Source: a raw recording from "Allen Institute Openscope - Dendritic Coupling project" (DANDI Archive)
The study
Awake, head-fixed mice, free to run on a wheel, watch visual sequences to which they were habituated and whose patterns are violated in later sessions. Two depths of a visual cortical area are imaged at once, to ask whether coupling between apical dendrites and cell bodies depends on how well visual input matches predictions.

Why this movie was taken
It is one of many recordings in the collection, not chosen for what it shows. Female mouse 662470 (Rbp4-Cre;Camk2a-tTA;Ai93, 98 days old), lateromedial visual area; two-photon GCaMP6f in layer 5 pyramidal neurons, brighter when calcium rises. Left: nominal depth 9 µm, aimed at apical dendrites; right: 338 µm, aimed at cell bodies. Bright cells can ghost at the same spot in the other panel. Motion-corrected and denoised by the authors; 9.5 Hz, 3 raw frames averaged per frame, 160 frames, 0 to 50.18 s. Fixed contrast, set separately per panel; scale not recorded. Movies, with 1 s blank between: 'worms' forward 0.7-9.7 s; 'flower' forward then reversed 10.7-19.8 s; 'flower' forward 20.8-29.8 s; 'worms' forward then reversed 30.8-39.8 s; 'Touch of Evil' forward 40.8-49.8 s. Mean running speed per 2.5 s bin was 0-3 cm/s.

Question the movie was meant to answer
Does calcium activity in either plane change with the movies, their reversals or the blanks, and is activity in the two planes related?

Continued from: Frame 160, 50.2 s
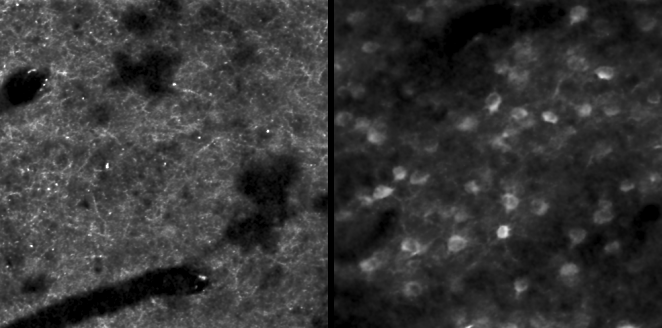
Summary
Layer 5 pyramidal neurons combine input to their somata and basal dendrites with input to tufts near the pia, and spikes can carry calcium signals between these compartments. Here firing was sparse: single somata flared and faded, usually within about a second, while most neighbours stayed steady. During the first 'worms', activity moved from cell to cell (2.2, 3.8, 4.4, 6.9, 8.5 s), and in the next blank one neuron fired strongly enough to light its basal dendrites (10.1-10.4 s). The first 'flower' was quieter, apart from a pair of somata at 11.4 s. In forward 'flower', a three-cell group fired at 22.4-22.7 s, and a run of bursts was joined by tuft branches (26.8, 27.5, 29.0 s). In the second 'worms', the same three cells fired at 32.2-33.2 s, and a strong two-plane event at 35.7 s repeated the pairing seen at 6.9 s. After about 39 s both planes were quiet, with only modest events through 'Touch of Evil', and they ended near their starting state.

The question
The movie answers this partly. No population-wide change followed any movie onset, reversal or blank; reversal times are assumed to fall halfway. One group of three cells fired in the same order about 1.5-2.4 s after three of the five onsets (0.7, 20.8, 30.8 s), for two different movies, which hints at a delayed onset response or a recurring spontaneous sequence. The burst in the first blank (10.1-10.4 s) began to build before the movie ended and was not repeated after 'Touch of Evil' (50.2 s). Bursts at 26.8-29.0 s had no transition to explain them. The planes are related: one soma fired with the same scattered tuft segments at 6.9-7.3 and 35.7 s, and one edge cell with the same branch at 21.5-21.8 and 38.5-38.8 s. Timing was also shared once at 27.5-28.1 and 29.0-29.7 s. The relation is incomplete. Weaker bursts of the first soma (2.2, 16.7 s) left its segments dark, strong bursts at 4.4 and 22.4 s had no tuft partner, and tufts lit without a soma at 6.0 and 34.7-35.1 s. No dendrite was traced, so these are probable pairs, not proven ones.

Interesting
1. Coupling seems to depend on burst strength: the repeated pair appeared only when its soma fired strongly. This agrees with sparse-labelling work in which nearly all tuft events were seen in the soma, but many somatic events faded on the way to the tuft [PMC6974354]. I am fairly confident of the repeat, moderately of the cause. Tuft branches also tended to fade before the soma (29.0-29.7, 35.7-36.3 s), though not at 6.9-7.6 s, where saturation was slight; the gap at 27.5-28.1 s may come from saturation. Faster imaging of sparsely labelled neurons, without saturation, would test both.

2. A deep trunk-like dendrite flared without an attached soma at 5.7 and 24.0 s, and both times the same superficial segments peaked about 0.6 s later. The repeat suggests a linked sequence. The lag is too long for a spike in one dendrite, so different cells, with somata outside the plane, are likely. I am fairly confident of the sequence, less so of the origin. A structural z-stack could trace the trunk.

3. The three-cell group near the deep vessel kept its order after 'worms' and 'flower' onsets alike (2.2-2.8, 22.4-22.7, 32.2-33.2 s), which argues against tuning to one scene feature. It stayed silent after the onsets at 10.7 and 40.8 s, so onset drive is uncertain. My confidence in the repeat is high, in its cause low. Many repeats with varied blank lengths, and with running and pupil records, would test it.

